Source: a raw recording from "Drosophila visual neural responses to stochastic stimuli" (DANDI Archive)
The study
The authors alter ion channel expression in single cell types of the fly motion-detection circuit and ask how the timing of excitatory and inhibitory inputs sets the speed tuning of the direction-selective T4 (light edges) and T5 (dark edges) neurons. T4 is excited by Mi1 and Tm3 and inhibited by Mi4 and the amacrine cell CT1.

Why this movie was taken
It is one of many recordings from control and manipulated flies, not chosen for its content. By its label (T4T5_GC6f_CT1) it is a genetic control with the CT1 driver and no manipulation; the fly is female. T4 and T5 express GCaMP6f, brighter when calcium rises, imaged in the living optic lobe by two-photon (930 nm). Left: fluorescence. Right: dF/F against each pixel's 25th percentile in this clip, -36.2% (black) to +505.1% (white), dim pixels damped. The clip covers 0 to 59.69 s, raw frames 1-780 of 12762, four averaged per frame, about 0.31 s apart if the stated 13 Hz is right (the series header says 3 Hz). Frames appear already motion-corrected, so black margins and jumps may occur; bleaching is uncorrected. Stripes or uniform flicker are probably stray stimulus light. Visual stimuli were used, but their identity and times here are not stored. Scale unknown; orientation may be rotated or mirrored.

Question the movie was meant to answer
When and where does calcium change in T4 and T5 neurons of a control fly during a visual stimulation session?

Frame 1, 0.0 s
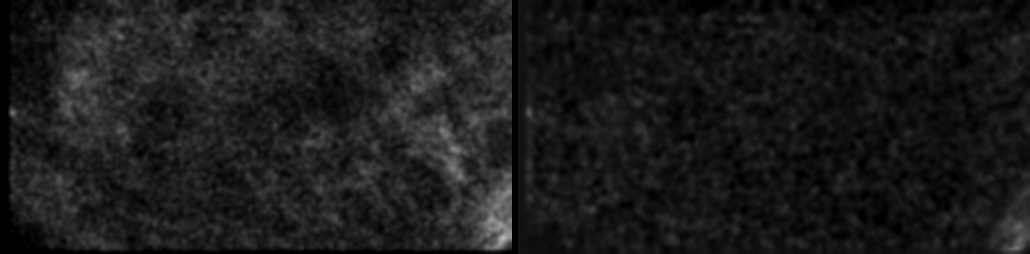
T4 and T5 are the first direction-selective neurons of the fly's motion pathway. From other work, each T4 dendrite in the medulla combines excitation from Mi1 and Tm3 with spatially offset inhibition from Mi4 and CT1, so a light edge moving the preferred way depolarises the cell more than one moving the opposite way. T5 does the same for dark edges in the lobula. Both send axons to the lobula plate, where four layers each collect cells tuned to one cardinal direction. Depolarisation opens voltage-gated calcium channels, and GCaMP6f reports the calcium with a lag and a decay of a few hundred milliseconds. In this unmanipulated control, the recording asks when and where that calcium rises.

At the start the neurons are near resting calcium. Dim GCaMP6f fluorescence outlines two patchy bands of labelled neurite separated by darker tissue, probably neuropil containing T4/T5 processes, though the layers cannot be assigned yet. dF/F is low and grainy almost everywhere, and the close-up shows only noise-sized flecks, so no terminal group is clearly active. One corner is bright and above its own baseline; this could be active neurites, or tissue shifting at the field's edge.

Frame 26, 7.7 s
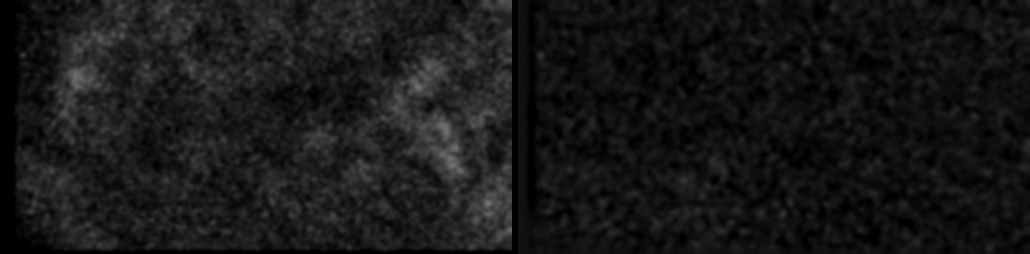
The T4 and T5 neurites stay close to resting calcium for nearly the whole interval, with two local exceptions. The bright corner falls steadily to baseline by about 1.5 s and does not return. That drop is fast enough to be the end of a calcium transient, with calcium pumped out and GCaMP6f releasing it. However, the labelled bands also change slightly in appearance over the same second, so settling of the tissue at the start of the recording could explain it too. Later a single small spot beside one band brightens in both signals, peaks at 3.4 s and fades by about 4.9 s. It is probably a brief transient in one branch or terminal, because nothing around it changes.

Elsewhere the two bands keep their basal glow while dF/F stays at noise level, so their brightness probably reflects how much labelled neurite is present rather than activity. In other recordings, T4 and T5 show little calcium signal without motion in their preferred direction. The quiet therefore fits a blank or static screen, or a stimulus that does not drive these cells, but the stimulus times are unknown. It gives a resting baseline for judging later responses.

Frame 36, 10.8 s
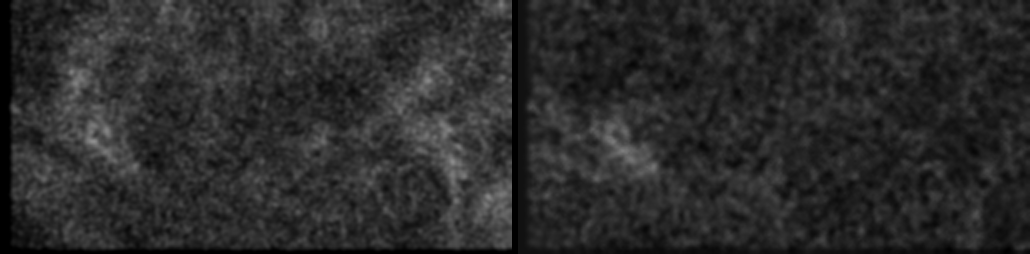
A local group of T4/T5 neurites has probably just become active, the first clear candidate for a response since the quiet baseline. Between 10.2 and 10.8 s, an elongated patch along the lower part of one labelled band brightens in both raw fluorescence and dF/F, while the opposite band shows no comparable rise. A rise this quick and confined fits depolarisation opening calcium channels in cells that share a patch of visual space or a preferred direction; one frame cannot separate these, or T4 from T5. The opposite band also changes outline slightly, so some tissue movement may contribute.

Fainter patches at 9.2 and 9.8 s, in this band and in the tissue between the bands, fade within a frame or two and could be weak transients or noise. From about 8.3 s dF/F also climbs steadily everywhere, reaching about 40% by 10.8 s. The climb adds about the same amount of light to dim and bright tissue alike, so it is stray screen light rather than calcium. The display is therefore probably brightening gradually, as when a light edge sweeps across it, and these neurites respond while it does so.

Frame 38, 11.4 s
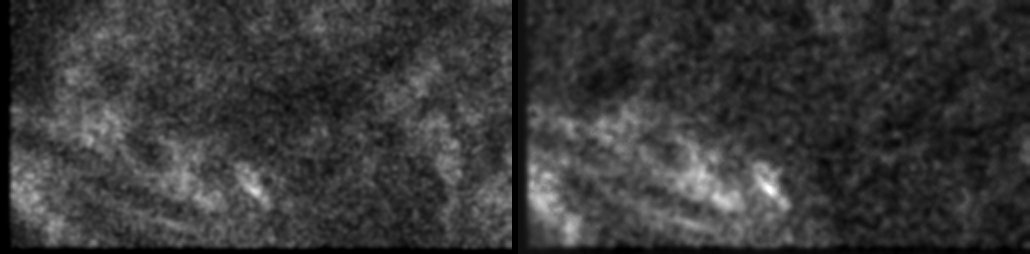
The response suspected at 10.8 s is real, and the calcium rise now travels through the T4/T5 population. The first patch surges by 11.1 s into several intense, bead-like spots, probably clustered terminals or dendritic branches. By 11.4 s it has largely dimmed, while neurites further along the same band stay active and a separate compact group beyond them lights up. Another group near the corner brightens too. The opposite band keeps its place and barely changes, so tissue movement cannot explain this sequence.

T4 and T5 map visual space retinotopically, so the advancing activity is probably an edge or bar crossing neighbouring receptive fields, each cell group being depolarised briefly as it passes. The first patch's rapid dimming fits calcium clearance and GCaMP6f decay once drive ends. Thin parallel fibres beside the band also brighten at 11.1 s; they may be axons or another layer's processes. The quiet opposite band could hold cells tuned to another direction or polarity, or looking elsewhere.

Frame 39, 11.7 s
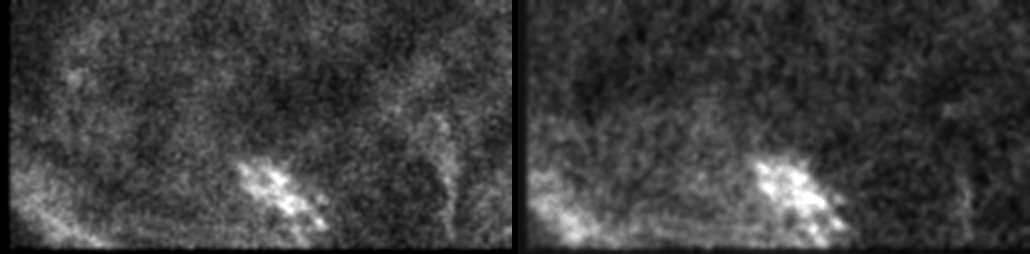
The calcium rise has moved on to the compact T4/T5 group that lit up beyond the band at 11.4 s, which is now the most active tissue in view. At 11.4 s this group held one elongated bright core; by 11.7 s it is a broad cluster of bead-like spots, probably many terminals or branches recruited together. Neurites behind it along the band fall back toward baseline in the same 0.3 s, so drive seems to pass from one group to the next, as expected if an edge or bar crosses neighbouring receptive fields.

The strip of neurites near the corner stays active, and its brightest part also shifts along its length, so it may be a second layer or cell set responding to the same stimulus.

A thin process in the opposite band becomes sharper, with only a faint dF/F rise. This could be weak activity or a slight change in focal plane. The tissue itself shifts very little compared with the distance the activity has covered, so a travelling response remains the explanation for the sequence.

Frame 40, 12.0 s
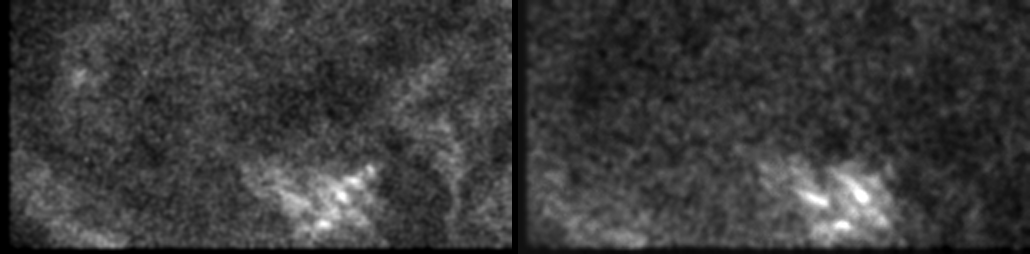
The calcium rise keeps moving through the T4/T5 population, now into neurites just beyond the group that peaked at 11.7 s. That group has fallen from a broad, intense cluster to a few faint strands, while a few discrete elongated and bulb-shaped spots on its far side have brightened in both raw fluorescence and dF/F. They are probably single branches or terminals. Loss at the trailing side with gain at the leading side within 0.3 s fits an edge or bar leaving one set of receptive fields and entering the next. The direction of travel is toward the opposite band.

The corner strip fades over the same interval, so its drive has probably ended and calcium is being cleared.

The opposite band changes outline again without a matching dF/F rise, and its thin process loses its faint signal. A slight focal shift explains this better than activity, and could also alter some details of the advancing spots.

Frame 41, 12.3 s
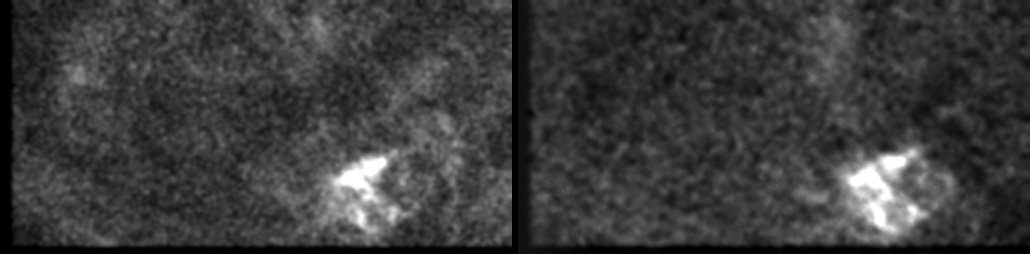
The T4/T5 neurites at the leading side of the wave are now strongly depolarised together. The scattered spots of 12.0 s have given way to a compact cluster of thick, joined patches, bright in raw fluorescence and reaching the top of the dF/F scale (about fivefold above baseline). Many branches or terminals are probably driven nearly at once, so their signals merge. The elongated spots on the trailing side have dropped close to baseline, while weaker dF/F appears just ahead of the cluster. This continued handover supports an edge or bar crossing neighbouring receptive fields. The trailing loss is quick for GCaMP6f decay alone, so a small focal shift may sharpen it, and the opposite band does blur again.

The corner strip is now almost at baseline, consistent with its drive having ended. A faint patch far from the cluster, across the darker tissue, rises in both raw fluorescence and dF/F. It could be another T4/T5 group starting to respond, but one weak frame cannot establish that.

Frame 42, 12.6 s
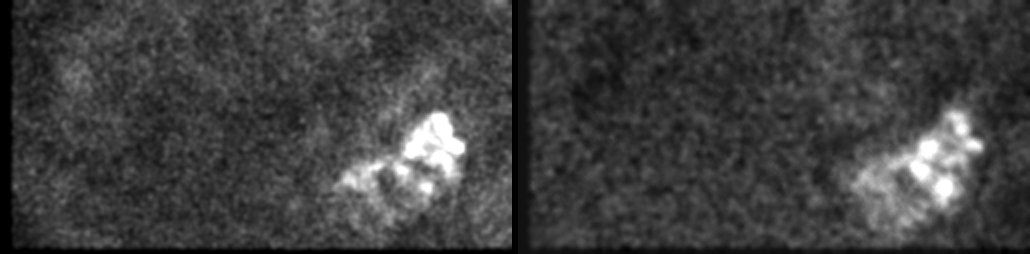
The calcium rise has passed to the next T4/T5 neurites, the ones that showed only weak dF/F ahead of the cluster at 12.3 s. They now hold several separate, rounded spots near the top of the dF/F scale, probably boutons or thick branches of individual cells. The furthest of them belong to the opposite band itself, which the wave has now reached; they are as bright in raw fluorescence but lower in dF/F, probably because that tissue already glowed more at rest.

The group that peaked at 12.3 s has dropped to a diffuse, intermediate dF/F rather than to baseline. This graded tail is what calcium clearance and GCaMP6f unbinding should leave after drive ends, so it needs no focal shift, unlike the sharper loss one step earlier. Sequential activation of neighbours still fits an edge or bar crossing adjacent receptive fields.

The faint patch across the darker tissue has fallen to less than half its 12.3 s dF/F. A patch at the same place also brightened briefly at 11.1 s, so this is probably a weakly driven T4/T5 group giving short transients, rather than noise.

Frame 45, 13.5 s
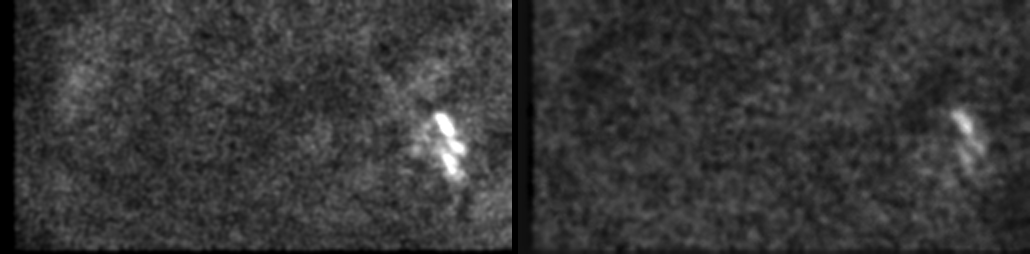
The wave of T4/T5 activation ends in the opposite band, having crossed the whole field from the band where it began. At 12.9 s neurites in that band's lower arm surge to the top of the dF/F scale as one merged mass, while the rounded spots behind them begin to fade and the 12.3 s cluster nears baseline. By 13.2 s mainly a row of elongated processes in this arm remains strongly active, and by 13.5 s these too have dropped to a modest dF/F. A rise within about 0.3 s and a fall over the next 0.6 s fit brief depolarisation followed by calcium clearance and GCaMP6f decay.

The row is still between two and three times its resting brightness at 13.5 s, so most of its remaining glow is residual calcium. The band's upper arm shows only a slight rise, so the response selects one part of the band.

No group lights up beyond the row. The edge or bar may have left the receptive fields sampled here or stopped, or the next cells may lie outside the imaging plane. The even background rise stopped at about 12.6 s, just as the last group became active, so the stray light suggests that the screen had finished brightening.

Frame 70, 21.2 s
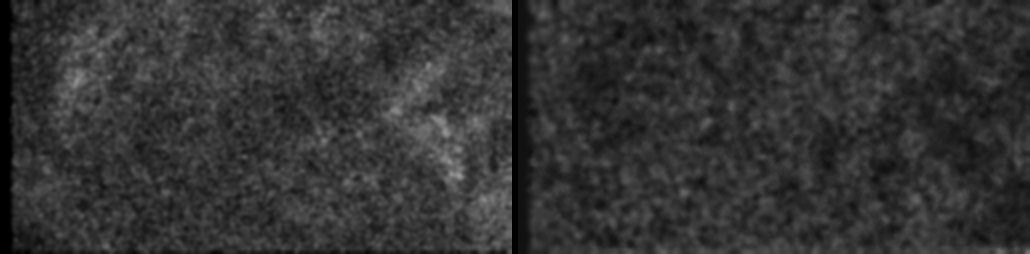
The T4/T5 neurons have returned to rest. The last active row loses its remaining dF/F by about 14.2 s, leaving a slight excess in raw fluorescence that fades by about 16 s, as expected once drive ends, calcium is cleared and GCaMP6f releases it. After that both bands keep only their basal glow, apart from a small renewed brightening of the row near 16.3–16.9 s, too weak to separate from a focal shift.

No cell group shows a second wave or a sustained response in these roughly seven quiet seconds. The earlier activity was therefore a discrete event, probably tied to one stimulus pass.

The even background lift does not fall with the calcium. It holds at about 70% dF/F from 14 to 20 s and only begins to fall near 20.6 s, so the screen probably stayed bright and static. T4 and T5 should be quiet then, because they respond to moving edges rather than to steady light.

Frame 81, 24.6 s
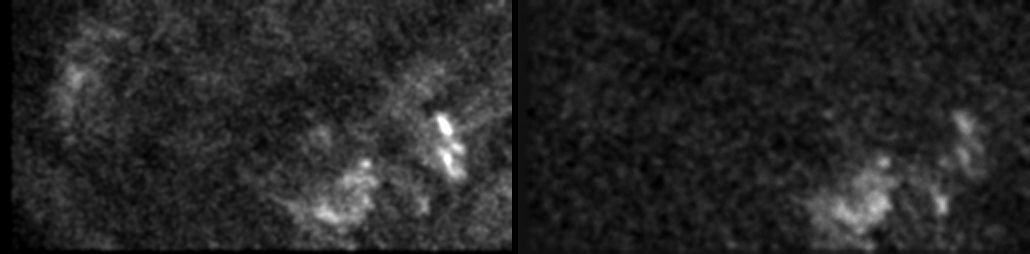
T4/T5 neurons respond again after about ten quiet seconds, with calcium once more passing across the field in the same order as the first wave. It starts in the band where that wave started: at 23.4 s this band roughly doubles in raw fluorescence with a modest dF/F rise. At 23.7 s a small patch just inward lights up, and by 24.0 s a long oblique strip in the darker tissue between the bands is strongly active. By 24.6 s the strip is near baseline, while a broad cluster further along and compact spots in the other band's lower arm, where the first wave ended, have risen. Brief, sequential drive again fits an edge or bar crossing neighbouring receptive fields.

The strip barely glowed at rest, so the darker tissue contains GCaMP6f-expressing neurites with dim resting fluorescence.

The even background light falls from about 70% dF/F near 20.3 s to about 32% at 22.8 s and stays close to that until 24.3 s, the reverse of the climb that accompanied the first wave. The screen was therefore probably darkening, and this pass may be a dark edge driving T5, though the calcium signal alone cannot identify the cell type.

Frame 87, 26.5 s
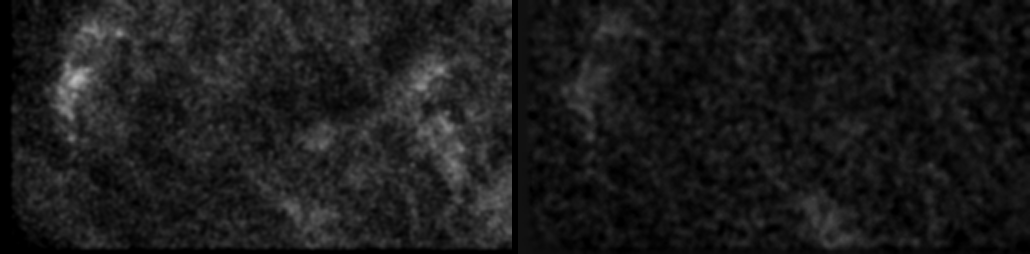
The second wave of T4/T5 activation peaks and ends within this interval. At 24.9 s the compact spots merge into an intense group, among the strongest dF/F of this pass, while the broad cluster beside it is already fading, so drive has passed from one group to the next. This is the row of neurites in which the first wave also ended, so both passes drive the same place last. By 25.2 s a smaller group beyond them lights up, and a thin curved process below shows calcium along much of its length, probably an axon or branch of an active cell. All of these are near baseline by 26.2 s, a fall that fits calcium clearance and GCaMP6f decay after brief drive. The order again suggests an edge or bar crossing neighbouring receptive fields, and the background light keeps falling throughout, as if the screen were still darkening.

The band across the darker tissue behaves differently: its raw fluorescence climbs from 25.2 s and its weak dF/F peaks near 26.2 s, joined by small spots above it at 25.5 s. This could be a late, weak response, but a slow focal change is possible. A faint patch where the broad cluster was persists, perhaps residual calcium or renewed weak drive.

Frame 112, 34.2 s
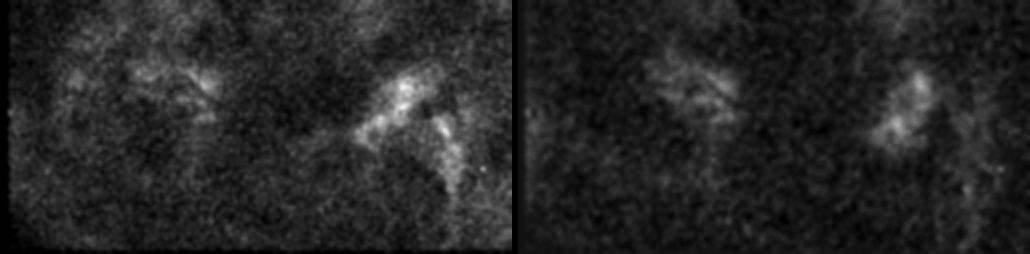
The T4/T5 neurons rest for about five seconds, then enter a third bout of activity. The weak signals left at 26.5 s are close to baseline by 27.7 s. The band across the darker tissue loses its extra raw fluorescence over the same time, so a brief, weak response explains it better than slow focal drift.

A thin oblique process between the bands brightens weakly from about 31 s and most clearly at 32.9–33.2 s, and is silent again by 33.8 s; it is probably an axon or branch of an early-responding cell. At 33.2 s, before the main response, a branching group beside the opposite band and a thin process in the brighter band begin to rise. By 34.2 s a stronger group joins them along one arm of the brighter band. The branching group leads by about a second, so the two sites are probably driven at different moments of the stimulus. The brighter band's other arm also rises in both signals, less strongly.

The even background light climbs from about 31.5 s, reaching about 20% dF/F, as it did before and during the first wave, so the display is probably brightening again.

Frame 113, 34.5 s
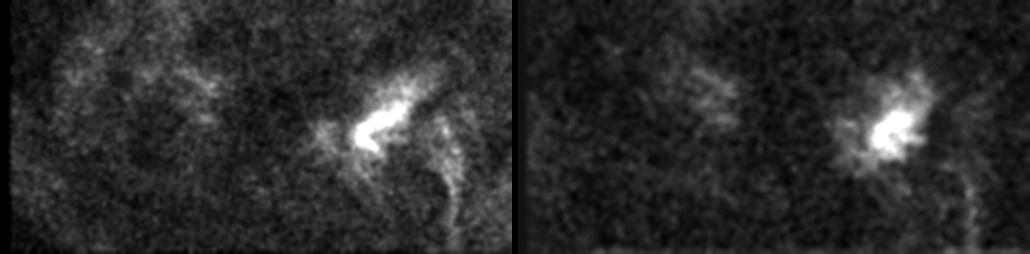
The T4/T5 neurites in one arm of the brighter band go from moderate activity to near-synchronous strong drive. Their separate patches merge within 0.3 s into a mass that reaches the top of the dF/F scale, so its true peak and fine structure are hidden. The surge is centred on the arm's inner end. The outer end, which held a bright spot at 34.2 s, has begun to dim, while weaker calcium appears in neurites just inward, toward the darker tissue. This shift again fits an edge or bar crossing neighbouring receptive fields, now probably advancing inward along the arm, opposite to the order of the first two waves.

The branching group beside the opposite band is already fading in both signals, as expected if its drive has ended and calcium is being cleared. It rose earlier and falls earlier than the arm, so it is unlikely to be another part of the same cells. The band's other arm keeps a thin process with weak dF/F, probably a modestly active axon or branch.

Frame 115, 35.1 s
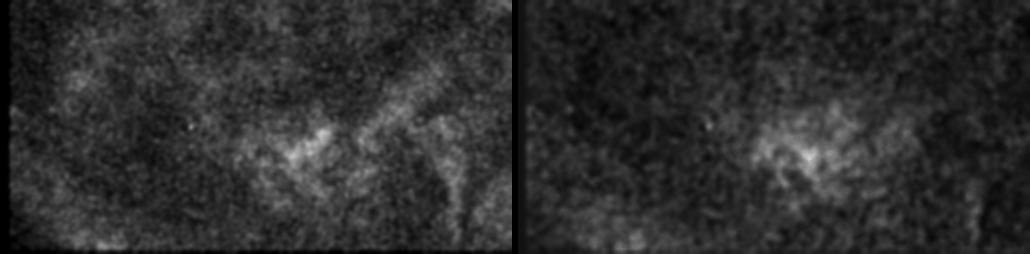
The calcium rise keeps passing inward through the T4/T5 neurites, as suggested at 34.5 s, but weakens as it goes. At 34.8 s the saturated arm falls to moderate dF/F, while its inner neighbours, only faintly active before, form a cluster with two strong spots, probably terminals or branches. By 35.1 s the arm is near baseline, those spots have faded, and the remaining activity is a dimmer, diffuse patch centred still further inward. This ordered handover again fits an edge or bar crossing neighbouring receptive fields, with calcium cleared behind it.

The falling peak may mean weaker drive, fewer responsive cells or neurites leaving the focal plane; the slightly blurred raw fluorescence at 35.1 s makes a focal shift possible.

The branching group beside the opposite band returns to baseline, and the thin process loses most of its weak signal. A faint rise in both signals across the darker tissue, at the field's edge, may be another group starting to respond, but one frame cannot establish that.

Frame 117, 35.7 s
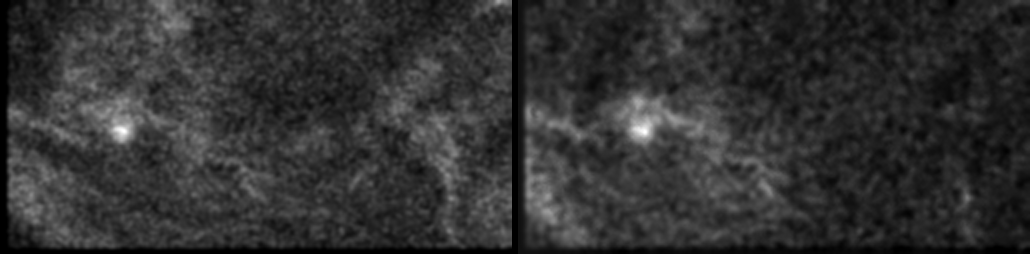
The T4/T5 calcium wave crosses the darker tissue and reaches neurites beside the opposite band. The diffuse patch of 35.1 s gives way at 35.4 s to an oblique strip further along. By 35.7 s that strip has faded to a few thin strands, while a compact rounded spot, quiet 0.3 s earlier, shines strongly in both signals with softer activity around it. The spot may be a cluster of terminals, a neurite bundle seen end-on or a cell body. Steps of about 0.3 s are too slow for voltage spreading along single neurites, so successive cells are probably being driven as an edge or bar crosses their receptive fields. The falling peak at 35.1 s therefore did not mean the response was ending.

The faint rise at the field's edge spreads along the corner tissue and persists, so it is probably a second responding group. Thin processes near the opposite band also show dF/F now; they may be axons of active cells, although a focal shift could help reveal them.

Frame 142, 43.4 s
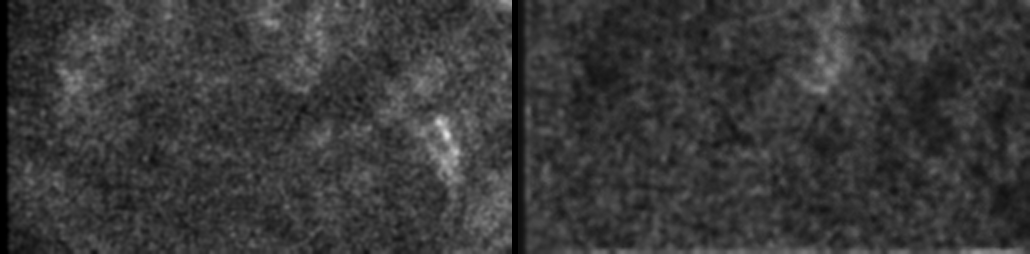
The third bout reaches its last step at 36.0 s, when the compact spot brightens further and neurites along the opposite band join it, the band reaching two to three times its resting brightness. All of this is near baseline by 36.9 s, as expected if drive stopped and calcium was cleared. The wave has thus crossed from one band to the other, in reverse order to the first two.

T4/T5 neurons then rest until about 40 s. From 40.3 s a group between the two bands, at the field's edge, shows moderate calcium in both signals. It dips at 41.8 s, peaks at 42.2–43.1 s while reaching further inward, and is weaker at 43.4 s. About three seconds in one place is much longer than GCaMP6f decay after a brief drive, and the two peaks suggest repeated or fluctuating drive. The same patch gave short transients during the first wave and the bands hold their position, so drift is an unlikely cause.

At 43.1–43.4 s the row in the brighter band gains about half its resting fluorescence with a small dF/F rise, so weak calcium entry is possible, though sharper focus is not excluded.

The background light rose to about 70% dF/F by 39–40 s and stays there, so this activity occurs while the screen is probably bright and steady.

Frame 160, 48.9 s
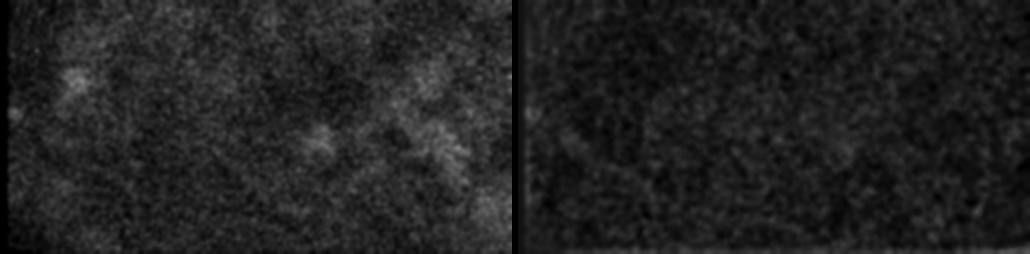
A fourth wave of T4/T5 activation crosses the tissue in the same order as the third. At 46.2 s a thin curved process below the brighter band and spots within the band rise modestly. At 46.5 s that process and the band's upper arm are strongly active. By 46.8 s calcium has moved to the arm's inner end and a compact cluster in the dim tissue; at 47.1 s the cluster reaches the top of the dF/F scale with fine processes leaving it; and at 47.4 s activity extends along an oblique process leading toward the opposite band. Only faint signal remains at 47.7 s, but at 48.3 s the opposite band brightens weakly, so it is probably the last step. Neighbours rising and falling within about 0.6 s fit an edge or bar crossing receptive fields, rather than one or a few cells firing alone.

The background light falls from about 65% to 20% dF/F between 46 and 48.9 s. The screen was probably darkening, so this may be a dark edge driving T5, as in the second wave. The curved process was active in that wave too.

The sustained group tapers and is at baseline by about 46.5 s, so its drive had faded. The row seen at 43.4 s dims by 44.6 s and flickers weakly afterwards, so brief calcium entry and focus both remain possible.

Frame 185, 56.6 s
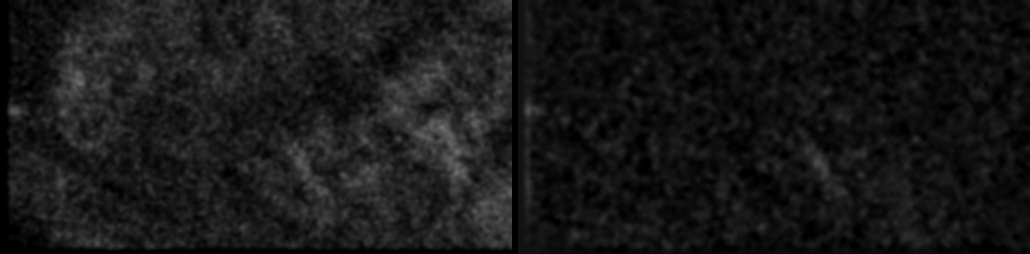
The T4/T5 neurons are mostly at rest, with no strong transient or handover between groups. At 50.8 s a small spot beside the opposite band brightens clearly in both signals, and the band itself gains raw fluorescence with faint dF/F from about 51.1 s; both fade by about 52.3 s. The same band and neighbouring spots also rose weakly at 25.5–26.5 s, just after the second wave, so a late, weak response to the end of a darkening phase is likelier than a focal shift.

In the dim tissue between the bands, the compact resting glow fades by 52.9 s. A thin oblique strip of neurites appears faintly at 54.2 s and, more clearly, from 55.7 s, remaining weakly raised in both signals through 56.6 s. It has the position and shape of the thin process that lit up at 32.9 s before the third bout. That recurrence favours weak real drive, possibly ahead of a new stimulus, although focal drift may contribute.

The background light reaches its floor by about 51 s and begins to climb again near 56.3 s, so the screen probably stayed dark in between.

